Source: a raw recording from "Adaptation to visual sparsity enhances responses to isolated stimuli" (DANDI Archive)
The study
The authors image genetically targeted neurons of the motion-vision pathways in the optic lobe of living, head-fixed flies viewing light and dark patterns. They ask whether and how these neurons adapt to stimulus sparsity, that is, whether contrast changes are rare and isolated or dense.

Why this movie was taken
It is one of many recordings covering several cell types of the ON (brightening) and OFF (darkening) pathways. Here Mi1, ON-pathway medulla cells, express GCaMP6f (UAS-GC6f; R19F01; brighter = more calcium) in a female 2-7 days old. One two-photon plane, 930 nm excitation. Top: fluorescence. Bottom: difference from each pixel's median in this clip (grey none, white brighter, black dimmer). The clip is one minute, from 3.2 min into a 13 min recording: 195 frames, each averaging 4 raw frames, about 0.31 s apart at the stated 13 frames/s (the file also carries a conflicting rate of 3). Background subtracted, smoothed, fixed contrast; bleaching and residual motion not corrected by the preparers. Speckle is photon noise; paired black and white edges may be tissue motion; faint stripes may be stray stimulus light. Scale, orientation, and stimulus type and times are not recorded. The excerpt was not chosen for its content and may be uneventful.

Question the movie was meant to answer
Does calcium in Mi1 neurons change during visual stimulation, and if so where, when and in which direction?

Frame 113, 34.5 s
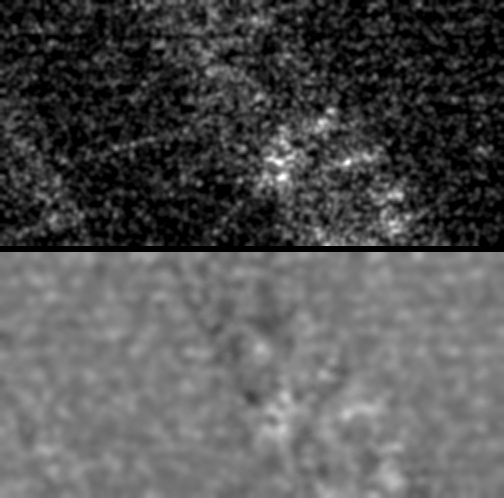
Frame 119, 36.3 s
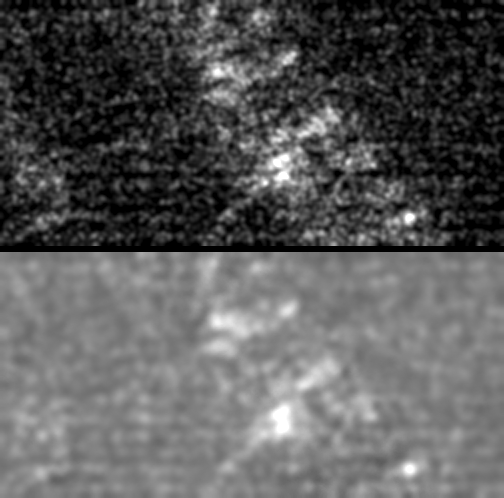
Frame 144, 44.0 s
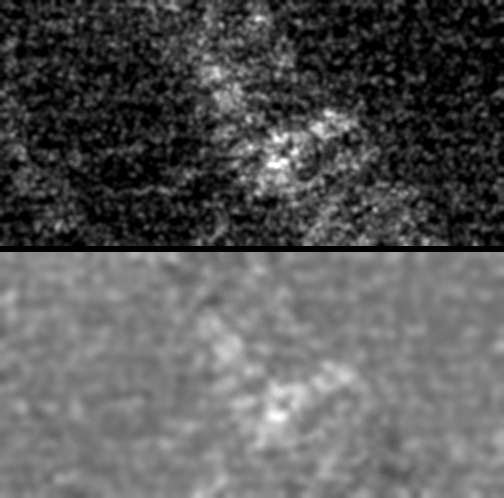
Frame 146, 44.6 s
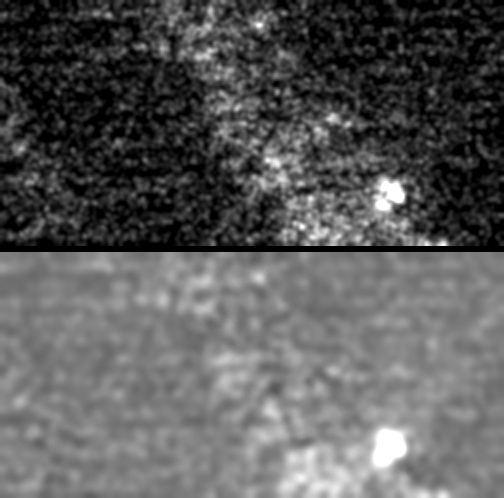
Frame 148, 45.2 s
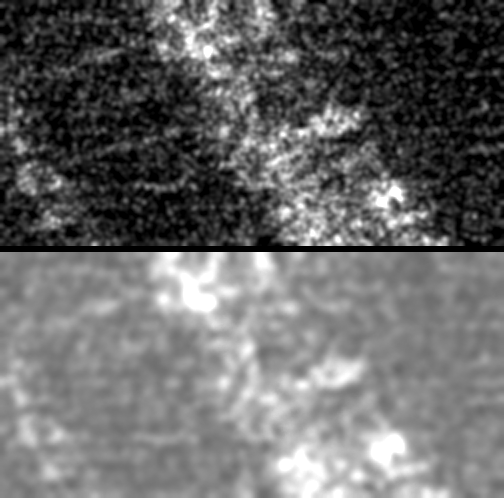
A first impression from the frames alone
One column holds raised calcium for about six seconds. Seen: the arbor is clearly above median at 35.7, 36.3, 37.2 and 39.1 s with a fixed two-lobed outline. The notes put its peak at 38.8 s and its return to median at 41.8 s, while the upper-end arbor next to it stays near median from 36.9 to 38.5 s. Established: Mi1 responses to brief brightening are usually described as transient, and GCaMP6f decays in well under a second, so indicator kinetics alone cannot stretch one short event to six seconds. Inference: repeated or lasting local brightening, a slow component of the Mi1 response, or a spontaneous plateau. It is the best candidate here for sustained single-column calcium.

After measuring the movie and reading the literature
One Mi1 arbor stays bright for several seconds
In one trial, one small arbor of a fly visual neuron stayed brighter than its neighbours for about four to five seconds, inside a longer active period in which much of the imaged tissue was raised; lasting light-driven responses of this cell type are already published, and what caused this one is untested.

Two tests that would decide the cause cannot be run: there is no stimulus log, and the raw frames are not supplied. What follows describes one arbor in one trial.

Mi1 cells relay brightening through the fly medulla, about one cell per column, so each arbor reports light at one point of the visual field. The first reader saw one arbor bright for six seconds and suspected something beyond the usual brief response.

The brightening is real. The arbor jumps about 43 raw units in one frame at 35.7 s, peaks near 76 at 38.5-38.8 s and is back at median at 41.8 s; noise is about 3 units. An outline drawn without the event shortens it to 3.7 s of continuous elevation with a weaker tail; the event-drawn outline gives 5 s. Both lobes and 5 of 5 slices move together, the upper neighbour is at median for 36.9-38.5 s, but a lower group is also raised for the first 2 s.

Excerpting and display could shape what we see. The median and the one-minute window set 'above median'; averaging four frames could fuse brief events; background subtraction and saturation are too small to create it. Indicator decay is excluded, since the arbor falls from +81 to +21 in 0.6 s after another event. Local depth change is not excluded.

The setting makes it ordinary. It lies in an active epoch at 21-45 s. Of 13 long local episodes, 12 are in that epoch and none in equally long quiet spans; six of the 12 are this arbor, the rest about three other places. A surrogate with the same slow fluctuations gives so long a run 5-6% of the time. In 2 of 2 other Mi1 movies elevation lasts 4-30 s, but mostly shared by many columns; the isolated form was seen in 0 of 2.

The premise that Mi1 is only transient is too strong: Mi1 GCaMP6f is reported to settle to a sustained plateau until light offset (PMC13211874). Against a simple match, the peak here comes 3 s late, and no rise was found in thin processes or the left arbor, though neither was traced to this cell.

I infer lasting or repeated light at this column (about 75%), more likely repeated or changing than steady. A spontaneous plateau (about 15%) remains possible. The source paper was not found; its abstract covers such neurons' responses only in general. What remains is one single-trial example of a known kind of response.

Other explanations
(a) Train of brief Mi1 events fused by indicator decay and 4-frame averaging: about 45%, a sub-case of the best explanation. For: bumps at 37.2, 38.5-38.8 and 39.7 s, shared by the lobes. Against: no return to median for over 5 s although the arbor can fall in 0.6 s. Testable only in raw frames, which are not supplied.
(b) Steady drive by a stationary bright patch: about 30%, the other sub-case. For: abrupt onset; patches with fixed borders for tens of seconds in 1 of 2 other Mi1 movies. Against: not flat, late peak.
(c) Spontaneous or intrinsic plateau in one column: about 15%. For: upper neighbour at median; single-arbor form not repeated elsewhere. Against: 0 of 13 long local episodes fall in quiet spans, though an intrinsic plateau gated by the active epoch would pass that test too.
(d) Focus, depth or lateral movement: about 4%. Against: shifts of at most 1 px per axis, sharp outline, neighbours not in concert. A local depth change needs a reference channel, which does not exist here.
(e) Slow indicator decay of one event: about 1%.
(f) Several cells in one ROI firing in turn: about 5%. Against: 5 of 5 slices and both lobes move together.

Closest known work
Nearest: PMC13211874 (opened, passages). GCaMP6f in Mi1 axon terminals; full-field light gives a transient, then a sustained plateau, back to baseline at offset (controls 5 flies, 24 cells). Same: cell type, indicator, lasting elevation. Differs: known full-field flashes, averages over cells, peak at onset; flash duration not found in the passages read. Left as new: only one single-trial, single-arbor example with a late peak and unknown stimulus, which is not a new kind of result.
PMC8967382 (opened, passages): L1, a main Mi1 input, has transient plus sustained, luminance-dependent calcium; 10 s flashes were used; L3 is sustained and also contacts Mi1. Differs: Mi1 calcium plateaus not shown in the passages read; opposite sign to light.
PMC7485980 (opened, passages): sustained L2 signal to light flashes; Mi1 only for receptor expression. Not a match.
PMC11450186 (abstract only): luminance gain control in Tm neurons; related topic.

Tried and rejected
Indicator decay: rejected by the 0.6 s fall. Lateral motion: not supported by registration. Outlining the ROI from the event: could lengthen it, so repeated with an independent outline, which shortened the continuous run from 17 to 12 frames. Frame shuffling (at most 5 frames at 99.9%) ignores autocorrelation and was set aside for phase randomisation, p=0.05-0.06. 14-part NMF: isolated the arbor and found other slow parts in the active epoch, but also parts active at 0-18 s, so activity is not absent in the quiet spans. Axon test: thin processes to the left did not rise (-0.2 in the episode, +2.7 before, +3.9 after, sd 7.4), nor did the left arbor (+4.4, +7.7, +4.0). This gives no support for a whole-cell event; the processes could not be traced to this cell. In a grid of 21 coarse ROIs, the 16-frame runs elsewhere were measured after 3-frame smoothing, where the arbor gives 18.

